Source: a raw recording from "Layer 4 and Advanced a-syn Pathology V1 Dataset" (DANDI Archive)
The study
Alpha-synuclein preformed fibrils, which seed Lewy-like aggregates, were injected into mouse primary visual cortex (V1). Neuronal calcium was then imaged there in vivo, in layer 4 at 3-6 months and, in Thy1-jRGECO1a mice, at an advanced stage (11-13 months).

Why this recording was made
It is one of many runs, spontaneous or with visual stimulation, collected to follow V1 activity. This is a spontaneous run from live Thy1-jRGECO1a mouse 1163, 12 months after injection; the file does not say whether it received fibrils or was a control. Two-photon imaging shows jRGECO1a, a red calcium indicator in excitatory neurons that brightens when they fire; it does not label aggregates. Left: fluorescence, fixed contrast. Right: same field, dF/F above each pixel's 30th percentile, 0% black to +35% white; fine speckle is noise and embossed edges are tissue motion. The clip is a 59.6 s excerpt (raw frames 893-1492 of 3000, 10 Hz), four averaged per frame, so 0.4 s apart, with rigid alignment (shifts up to 7 px) and smoothing in time and space; brief events are blurred. No stimulus is stated. Scale not recorded; the picture may be rotated or mirrored. The excerpt was not chosen for its content and may be uneventful.

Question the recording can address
Does fluorescence change during this minute of spontaneous activity, and if so where, when and for how long, as distinct from noise and motion?

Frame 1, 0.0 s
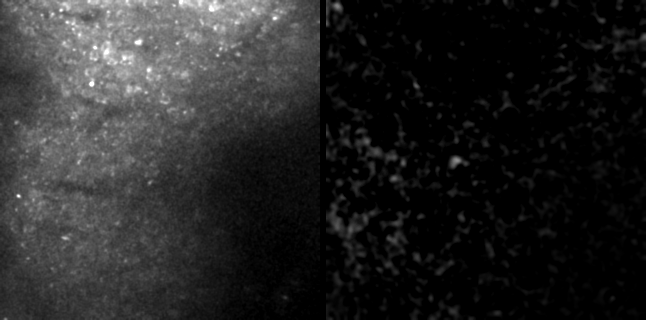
In this primary visual cortex, excitatory neurons carry jRGECO1a, which brightens as calcium enters through voltage-gated channels during spiking. Their cell bodies sit in neuropil, a felt of dendrites and axons whose mixed calcium signals make the diffuse glow. Without a stated stimulus, firing depends on ongoing cortical and thalamic input and on arousal. In other work, alpha-synuclein fibrils seed aggregates that impair synapses and can alter excitability, but this mouse's treatment is unknown and aggregates are unlabelled, so the run probes only spontaneous activity in aged cortex.

At this moment the population looks mostly quiet, with most of the tissue near its own baseline in dF/F. The clearest exception is one compact site, modestly raised and possibly a soma or process with calcium left from recent firing; weaker patches in the neuropil to its left could be low-level activity, noise or slight movement. The bright puncta in the fluorescence view show little matching dF/F, so brightness alone does not mean firing; they may be indicator accumulated in lysosomes, as reported for jRGECO1a, or age-related lipofuscin. Dark streaks are probably blood vessels, and the large dim area probably lies under a vessel or poor optics, so silence there is uninformative.

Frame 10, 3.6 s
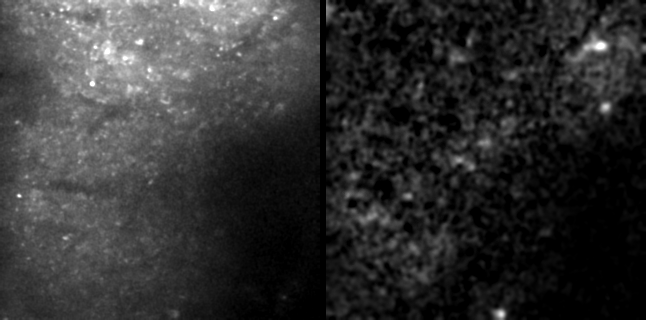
A few excitatory neurons or their processes have probably begun firing, together with the neuropil around some of them. Between about 1.2 and 1.6 s, two sites beside the large dim area, one compact and one elongated, and a third at the lower field edge rise in dF/F. All three are still raised at 3.6 s, as is a diffuse patch of neuropil between the first two. In Thy1-jRGECO1a mice the signal halves within about 0.2 s once firing stops [PMC6181368], so two seconds of elevation suggests repeated spiking, perhaps from shared input. A depth shift is an unlikely cause of their near-simultaneous onset: the bright puncta keep their contrast and place from 1.6 to 2.8 s while all three sites brighten in fluorescence.

Another site, far across the field, rises by 0.8 s and is gone by 2.4 s, as a brief burst would be. The original site fades by 0.8 s, with weak signal nearby again at 3.6 s. The wider field dims by several percent at 2.4 s, then brightens. Because puncta change little during the dip, it probably reflects falling neuropil activity, and the three persistent sites outlast it.

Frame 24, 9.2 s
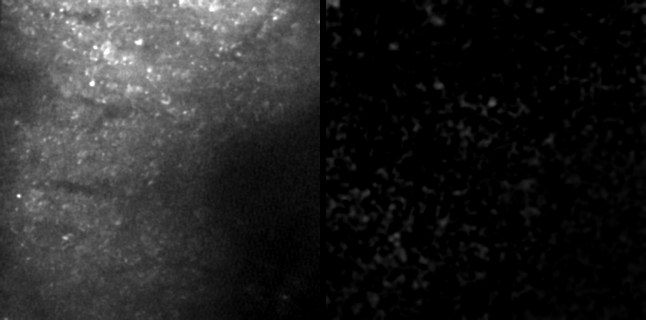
Individual excitatory neurons now fire in short bursts, at different sites from those active earlier, and some overlap. The three persistent sites have faded or gone by 4.4 s, ending roughly together, just as two neighbouring sites in the bright tissue rise while the wider field dims. A site at the field corner brightens sharply by 5.2 s, holds to 6.0 s and is gone by 6.4 s. The strongest event builds in one probable soma: weakly raised from 6.0 to 7.2 s, it reaches the top of the dF/F range by 7.6 s, stays there to 8.4 s, brightens in fluorescence too, and leaves only a faint trace at 9.2 s. That time course fits a few spikes followed by a burst, then calcium clearance. An elongated site is raised from 8.0 s, peaks at 8.4 s and is gone by 9.2 s, and the site that burst at 0.8 s flares again beside the soma at 8.4 s, so at least three neurons or processes are active together.

The surrounding signal rises at 5.6 and 8.4 s, then nearly vanishes at 9.2 s. The bright puncta keep their contrast and place through this drop, so ebbing shared input to the neuropil explains it better than a shift in depth.

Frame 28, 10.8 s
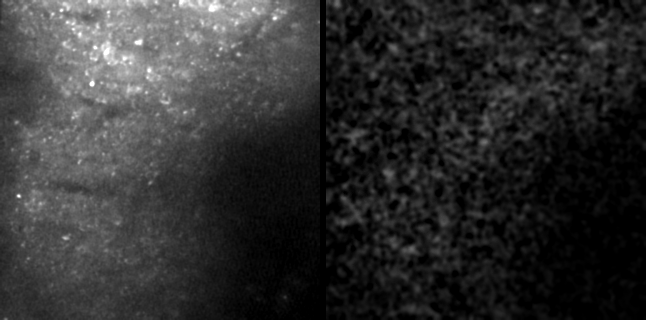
The neuropil is probably becoming more active across much of the visible cortex, after a short lull in which only a few spots stood out. At 9.6 s the wide signal is as low as at 9.2 s, but three compact sites, possibly somata or clustered processes, are already weakly raised. The diffuse rise then starts at 10.0 s and builds through 10.8 s. One site, near the edge of the large dim area, stays visible throughout; the other two largely merge into the surrounding rise. A small bright site left from 9.2 s has faded by 10.0 s, as calcium clearance would allow.

The broad rise is weak, only a few percent and well below the earlier soma burst. Its gradual build-up fits many dendrites and axons receiving shared cortical, thalamic or arousal-related input. The bright puncta stay equally sharp throughout, so tissue returning to its usual depth is an unlikely cause, but so weak and diffuse a rise is not by itself evidence of synchronous firing.

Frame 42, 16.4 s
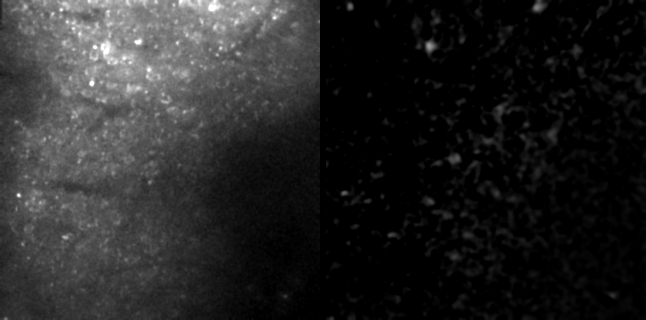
Excitatory neurons first burst together in a widespread group, then return to brief, scattered bursts. At 11.2 s the neuropil signal peaks, and the elongated site above the large dim area rises to about 35% dF/F together with the compact site bordering that area and cells at the opposite field edge; the lower-edge site follows by 11.6 s. The elongated, bordering and lower-edge sites are the same three raised from 1.6 to 4 s, so shared input probably recruits them again. The elongated site is gone by 12.8 s.

One probable soma far from the dim area is then raised at 12.8 s, stronger at 13.6 s and gone by 14.4 s, as summed spikes followed by calcium clearance would look. The lower-edge site is quiet by 13.6 s, then stronger at 14.4 s on its own, a second burst.

The neuropil signal rises again at 13.6 s alongside several compact sites and fades gradually through 16.4 s. The curved edge patterns then show a small sideways movement, but the puncta keep almost all their contrast, so ebbing input probably explains most of the fade. A site in the brightest tissue, raised at 14.4 s and faint at 15.6 s, is bright again at 16.4 s; renewed firing is likely, although it overlaps a bright cluster.

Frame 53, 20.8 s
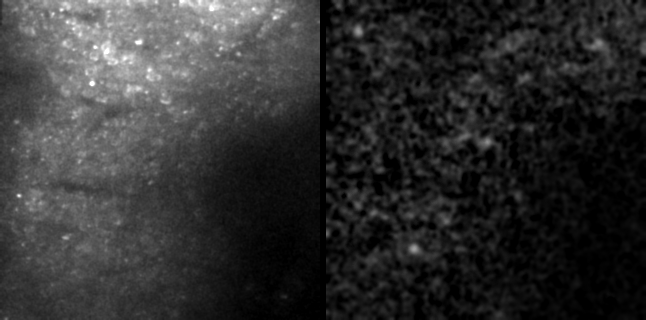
Excitatory neurons still fire in brief, scattered bursts, while the neuropil signal recovers unevenly from its low at 16.4 s. The doubtful site in the brightest tissue persists at 16.8 s, after the small sideways movement has reversed, then fades through 18.0 s; that argues for residual calcium rather than displacement. A compact site near the field edge is strong at 17.2 s, peaks at about 34% dF/F at 17.6 s, weakens at 18.0 s and is nearly gone by 18.4 s. It lies where a soma burst at 13.2 to 13.6 s, so the same cell has probably fired again.

Another probable soma or process near the corner is raised at 17.2 s, lost at 18.0 and 18.4 s, then visible again by 18.8 s and at 20.8 s, suggesting repeated bursts. The elongated site that flared at 8.4 s also returns briefly at 18.8 to 19.2 s. Near the large dim area, one site stays raised from 20.0 to 20.8 s, while another, farther away, builds to a clear peak at 20.8 s.

The neuropil is broadly raised by 20.0 s and its strongest patches then shift, perhaps through changing shared input. The rise remains weak, so it does not establish synchronous firing.

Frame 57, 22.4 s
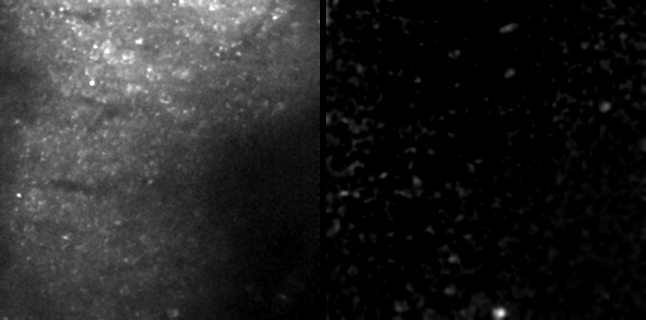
Several excitatory neurons burst almost together, giving the most intense clustered activity so far. By 21.2 s, two widely separated sites reach high dF/F: the elongated one, only weakly raised at 20.8 s and perhaps a soma with a process or two neighbouring cells, and a probable soma at the lower field edge, silent just before. Both were active together near 1.6 to 4 s and at 11 to 12 s, and the compact site bordering the large dim area joins them again, strongest at 21.6 s. The same three cells thus seem to be recruited repeatedly by shared input. The elongated site is still intense at 21.6 s, fades at 22.0 s and is gone by 22.4 s, as a burst and calcium clearance would look. The edge soma also appears in the fluorescence view, peaks near 21.6 s and remains clear at 22.4 s, suggesting a longer spike train.

The neuropil is raised at 21.2 s, then its signal drops first in the brightest tissue at 21.6 s and nearly everywhere by 22.4 s. The puncta lose about a seventh of their contrast at 21.2 s, a modest depth shift. They remain soft while the neuropil dims, so ebbing input is the better explanation for the fall, and the edge soma outlasts it.

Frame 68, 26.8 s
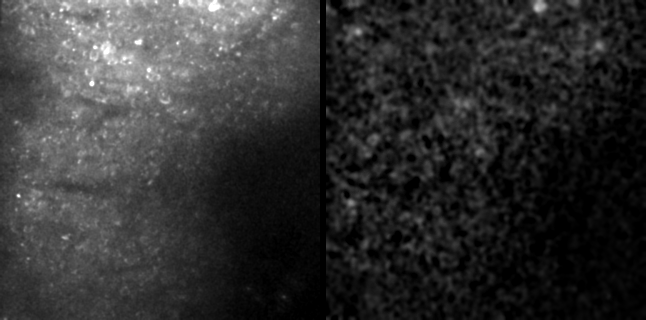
Excitatory neurons return to separate, brief bursts as the clustered activity ends, and the neuropil then brightens broadly again. The edge soma has nearly lost its signal by 23.2 s, just as the surrounding neuropil recovers; these opposite changes strengthen the case that it held real calcium. It is weakly raised again at 26.0 s, perhaps from a few more spikes.

A different probable soma flares at 23.2 s, leaves a faint trace at 24.0 s and is gone by 24.8 s, as a burst and calcium clearance would look. Another is weak at 24.8 s, peaks at 25.2 s and disappears by 26.0 s, while a weaker site nearer the brightest tissue lasts from 24.0 to 25.2 s. They seem to take turns rather than fire together.

The neuropil signal retreats toward one side at 24.0 s, is low at 26.0 s, then rises over most of the visible cortex by 26.8 s, with a bright site at the field edge. Shared input could produce this, but such a fast, field-wide rise could also be a depth shift.

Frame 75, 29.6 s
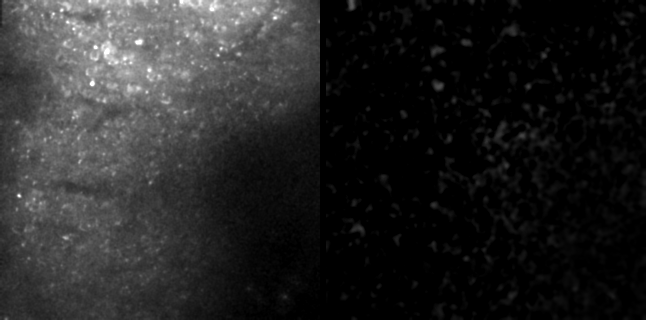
Excitatory neurons continue to burst at separate sites, while the neuropil signal shifts from one part of the cortex to another. The edge site seen at 26.8 s fades by 27.2 s and is gone by 27.6 s. By then the signal has dropped across much of the brighter tissue, yet it stays about 5% above baseline beyond it toward the opposite corner, where compact sites, including the one bordering the large dim area, strengthen through 28.0 s. The bright puncta remain sharp and in place, so this uneven pattern probably reflects local input rather than tilting tissue.

By 28.8 s those sites have faded and the diffuse signal has returned to the other side. There, one probable soma is intensely raised, close to where weak signal appeared at 26.8 to 27.2 s. It is faint at 29.2 s and gone by 29.6 s, as a burst and calcium clearance would look.

The wider signal then collapses within 0.8 s. Fine structure barely changes during this fall, which makes a shared loss of neuropil activity more likely than movement. Two small sites in the brightest tissue remain and may hold calcium.

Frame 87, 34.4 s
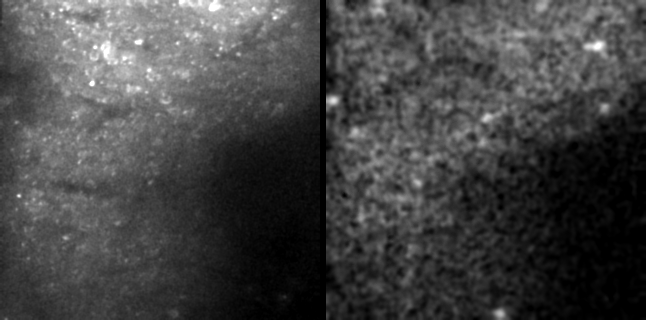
The neuropil brightens across nearly all the visible cortex between 33.6 and 34.4 s, more strongly than in earlier rises, gaining about 11% in 0.8 s. Shared cortical, thalamic or arousal-related input could drive so many dendrites and axons together. The bright puncta keep nearly all their contrast and stay in place up to 34.4 s, so this onset is hard to explain as a depth shift. Several compact sites exceed the glow, including the elongated one above the large dim area, the compact one bordering that area, and the lower-edge soma, which is also visible in fluorescence. These are the three sites that rose together earlier. A cell at the opposite field edge, active with them at 11.2 to 11.6 s, joins them again.

Before this rise, two sites recur at the same places. One probable soma bordering the brightest tissue is raised at 30.4 s, faint at 31.2 s, then strong at 32.8 and 33.6 s while its surroundings stay low. It brightens in fluorescence too, favouring repeated bursts. The other is one of the doubtful sites from 29.6 s; it overlaps a bright cluster, so displacement remains possible. Neither stands out at 34.4 s, perhaps because calcium cleared or the surrounding signal masks them.

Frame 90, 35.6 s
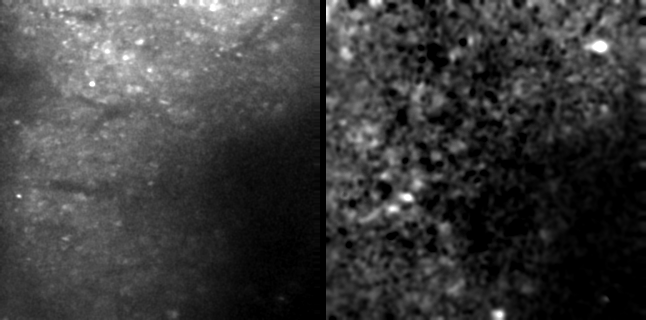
Several excitatory neurons keep firing as the broad neuropil rise peaks and then only partly subsides. The elongated site above the large dim area and the lower-edge soma, both raised at 34.4 s, reach high dF/F by 34.8 s and stay there through 35.6 s. They began before the surroundings dimmed, and the edge soma remains visible in fluorescence, so continued spiking is likely. The bordering site peaks with them at 34.8 s and then weakens. The opposite edge site fades by 35.2 s and is gone by 35.6 s, as calcium clearance would allow.

The neuropil is brightest at 34.8 s, falls unevenly by 35.2 s and is still about 7% above baseline at 35.6 s. Over this time dark pits open in dF/F while the bright puncta lose about a fifth of their contrast and rearrange. The tissue has therefore probably shifted in depth, after the rise began, and the later changes cannot be read as input alone.

Two neighbouring sites on either side of the dark vessel flare at 34.8 s; one fades while the other persists with a streak beside it. The vessel itself hardly moves, so firing cells or a process are likely, although the depth shift may have brought the second site and its streak into view.

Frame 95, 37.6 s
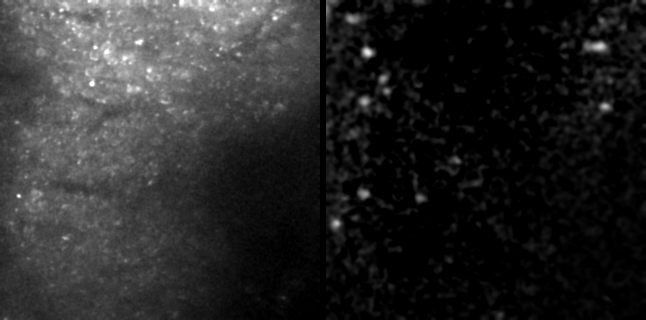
A new group of excitatory neurons probably bursts almost together while some of the earlier set keep firing. The lower-edge soma weakens from 35.6 s but stays raised through 37.2 s and fades by 38.0 s. The pair by the dark vessel fades by 36.4 s while the dark pits barely change, which favours calcium clearance.

By 36.8 s, at least five compact sites on both sides of the field have risen, among them the one bordering the large dim area, and the elongated site, never silent since 34.4 s, strengthens again alongside brighter neuropil. Shared input could recruit them all. The pits begin to fill in and the puncta regain most of their contrast by 37.6 s, so tissue returning to its earlier depth could also help to reveal them. Their different fates favour firing: one falls sharply by 37.6 s, while a close neighbour remains bright. The elongated site is still raised then, more than 3 s after it appeared, suggesting repeated spiking.

The near-total neuropil drop at 37.6 s accompanies that refocusing, so it is weak evidence of silence.

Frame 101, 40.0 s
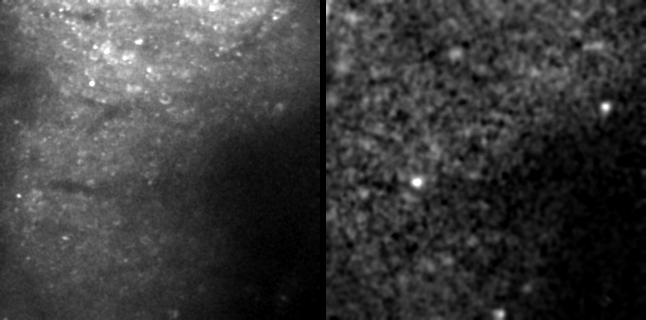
The cells that burst together mostly fall silent, and other excitatory neurons probably take over. Most of the compact sites from 37.6 s fade by 38.4 s, as calcium clearance would allow. Two neighbours beside the brightest tissue stay faintly raised, then strengthen again from 38.8 to 39.2 s before fading into their surroundings by 40.0 s. They rise at fixed places while the neuropil is still low, so renewed spiking is likely.

Three other sites build from 39.6 s to strong peaks at 40.0 s: one by the dark vessel, one at the lower field edge and one bordering the large dim area. The last was raised at 37.6 s and lost by 38.4 s, suggesting a second burst; it and the edge site are also faintly visible in fluorescence. Vessel displacement could contribute to the first.

The neuropil recovers gradually from 39.2 s, as returning shared input might produce, but the bright puncta lose contrast again, so a depth shift may add to this rise.

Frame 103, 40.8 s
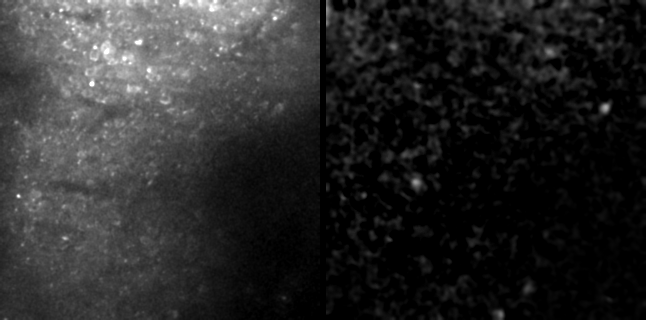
The three excitatory neurons or processes that peaked at 40.0 s probably stop bursting, and their calcium begins to clear. The site by the dark vessel and the one bordering the large dim area stay intense at 40.4 s, then weaken at the same places by 40.8 s, the vessel site more steeply. The lower-edge site also fades but remains visible. The vessel streak barely changes while its neighbouring site falls, so vessel displacement now looks less likely as the source of that signal.

The neuropil dims first in the lower tissue and beside the large dim area, lingers in the brightest tissue at 40.4 s, then falls almost everywhere by 40.8 s. The bright puncta regain slightly less than a tenth of their contrast, far less than during the refocusing at 37.6 s, although the neuropil falls by more than 7%. A small return in depth may therefore contribute, but ebbing shared input probably explains more of the drop. That the compact sites outlast the surrounding signal favours residual calcium from real firing.

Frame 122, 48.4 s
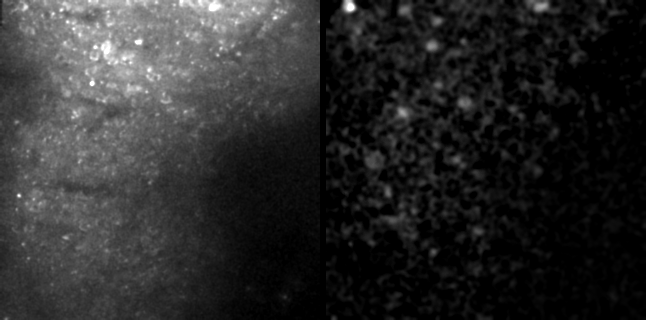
One excitatory neuron probably keeps spiking for several seconds while others burst briefly around it. Just beyond the brightest tissue, this compact site is weak at 44.8 s, strong at 46.0 s and still raised at 47.2 and 48.4 s. It stays in place while the neuropil falls and recovers, so a shared depth shift is unlikely to explain it; repeated spikes could renew its calcium before it clears.

Shorter events include a site near the dark vessel at 42.0 s, another near the field edge at 44.8 s and one in the lower tissue at 47.2 s, each gone by the next view. A probable soma in the brightest tissue peaks at 44.8 s, is lost by 46.0 s and returns weakly at 48.4 s; it overlaps a bright cluster, so displacement could contribute. The corner site also recurs, but alignment makes signal at the field border less secure.

The neuropil nearly vanishes at 43.2 and 46.0 s, recovering between and afterward; fluctuating input and motion remain inseparable.

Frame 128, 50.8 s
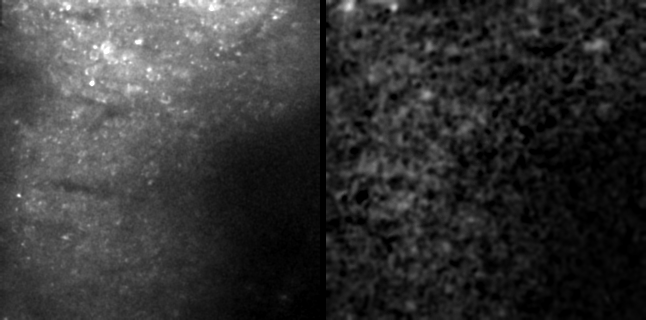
Excitatory neurons keep bursting briefly at separate sites while the neuropil fades, then brightens broadly. In the brightest tissue, the doubtful soma strengthens at 48.8 s and is nearly gone by 49.6 s. It rises as its surroundings dim, which favours firing, although the overlapping bright cluster still allows displacement. Two neighbours near the field edge, beyond the dark vessel, are weak at 48.8 s, strong from 49.2 to 49.6 s and almost gone by 50.0 s, as a shared burst and calcium clearance would look.

A site just beyond the brightest tissue, probably the long-lasting one, fades to a trace by 49.2 s, then strengthens again by 50.4 s with a close neighbour. Their rise precedes the broad brightening, so renewed spiking is likely; only the neighbour still stands out at 50.8 s.

The neuropil signal drops first in the brightest tissue, partly recovers by 50.4 s, then spreads within 0.4 s. Shared input could drive this, but the puncta blur simultaneously, so a depth shift probably contributes.

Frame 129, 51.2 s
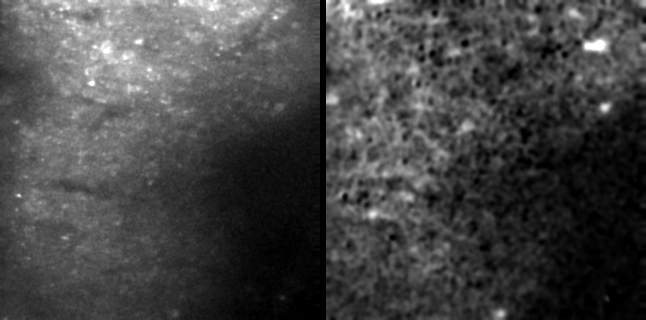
Several excitatory neurons probably burst almost together as the neuropil signal strengthens across most of the visible cortex. The elongated site above the large dim area, weakly raised at 50.8 s, reaches the top of the dF/F range within 0.4 s. This is probably the same cell or pair that flared during earlier clustered activity, suggesting that it is repeatedly recruited with the broader rises. Compact sites bordering the dim area and at the lower field edge also emerge and are faintly visible in fluorescence, which favours real calcium. A weaker site rises below the dark vessel, while the neighbour that stood out at 50.8 s merges into its surroundings.

Shared cortical, thalamic or arousal-related input could drive both the cells and the neuropil. However, the puncta blur further and dark pits multiply among them in dF/F, so a depth shift probably inflates the diffuse rise. The compact sites remain the stronger evidence for firing.

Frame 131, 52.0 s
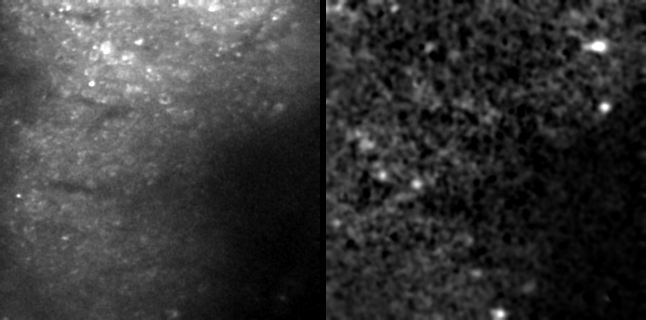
The clustered burst continues in several excitatory neurons and recruits others as the surrounding neuropil fades. The site bordering the large dim area and the one at the lower field edge strengthen by 51.6 s and remain intense at 52.0 s, so they probably keep spiking. The elongated site stays near the top of the range, but by 52.0 s one end dims while the other stays bright. That would fit two neighbouring cells, or a process clearing calcium faster than its soma.

Two compact sites beside the dark vessel rise within 0.4 s and persist at 52.0 s. They appear while the puncta are still blurred and outlast their sharpening, which favours firing, although vessel displacement could contribute. The weaker site below the vessel fades by 51.6 s and is gone by 52.0 s.

The neuropil thins slightly at first, then drops sharply by 52.0 s as the puncta refocus. A return in depth probably explains much of that fall, perhaps alongside ebbing shared input.

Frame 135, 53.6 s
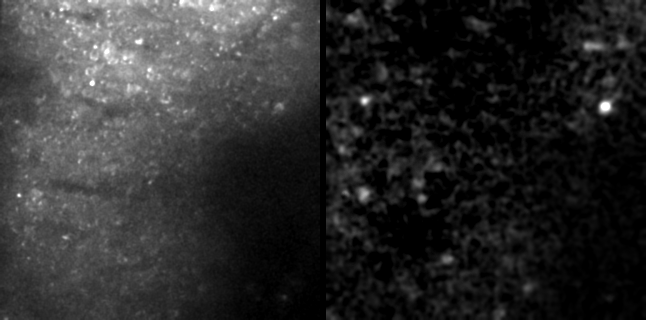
The clustered burst breaks up: most of its excitatory neurons fall silent, but one probably keeps spiking and others join. The site bordering the large dim area eases slightly at 52.4 s, then strengthens and stays intense through 53.6 s, more than 2 s after it emerged, so repeated spikes are probably renewing its calcium. The lower-edge site weakens at 53.2 s and is nearly gone by 53.6 s. In the elongated site, the dimmed end recovers by 53.2 s as the other weakens. That favours two neighbouring cells over a process simply clearing faster than its soma, before both fade.

Beside the dark vessel, the earlier pair fades one after the other, and a separate close neighbour is active from 52.8 to 53.2 s while the vessel barely moves. A compact site beyond the brightest tissue reappears by 53.2 s, where one of two neighbours was active around 39 s, and strengthens as its surroundings darken, which favours firing in the same cell.

The neuropil recovers modestly at 52.8 s, then falls, first in the brightest tissue. The puncta had already regained nearly all their contrast by 52.8 s, so this last fall probably reflects ebbing input more than refocusing.

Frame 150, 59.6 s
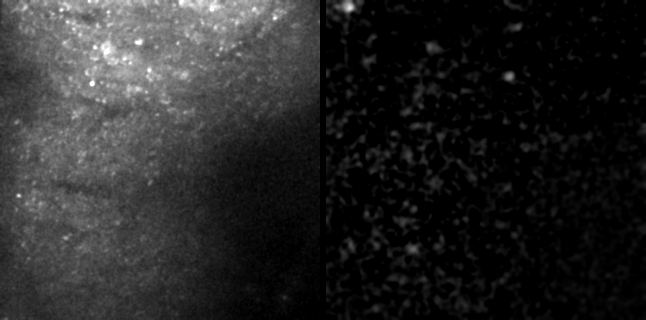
After one last burst in several excitatory neurons, this patch of cortex becomes quiet, with only weak local activity. At 54.4 s the neuropil brightens broadly while cells beyond the brightest tissue and beside the dark vessel are strong and the lower-edge site returns, peaking at 54.8 s, as shared input could produce. By 55.6 s the neuropil and the vessel-side cells are nearly silent, but the lower-edge site, one end of the elongated site and the one bordering the large dim area remain raised. The last has stayed active for over 4 s, probably through repeated spikes. All three are gone by 56.8 s, as calcium clearance would allow; the bordering cell also disappears from fluorescence while nearby puncta stay sharp, favouring real calcium.

Weak activity then resumes. A short streak in the brightest tissue, which motion could mimic, peaks near 58.0 s and fades. The corner site is raised from about 57.6 s and stays so to the end. The soma bordering the brightest tissue, active near 30.4 and 32.8 s, is raised again at 59.6 s. The minute thus supports brief, recurrent local firing. Many broad neuropil swings probably reflect shared activity, while those accompanied by blurring remain mixed with depth shifts.

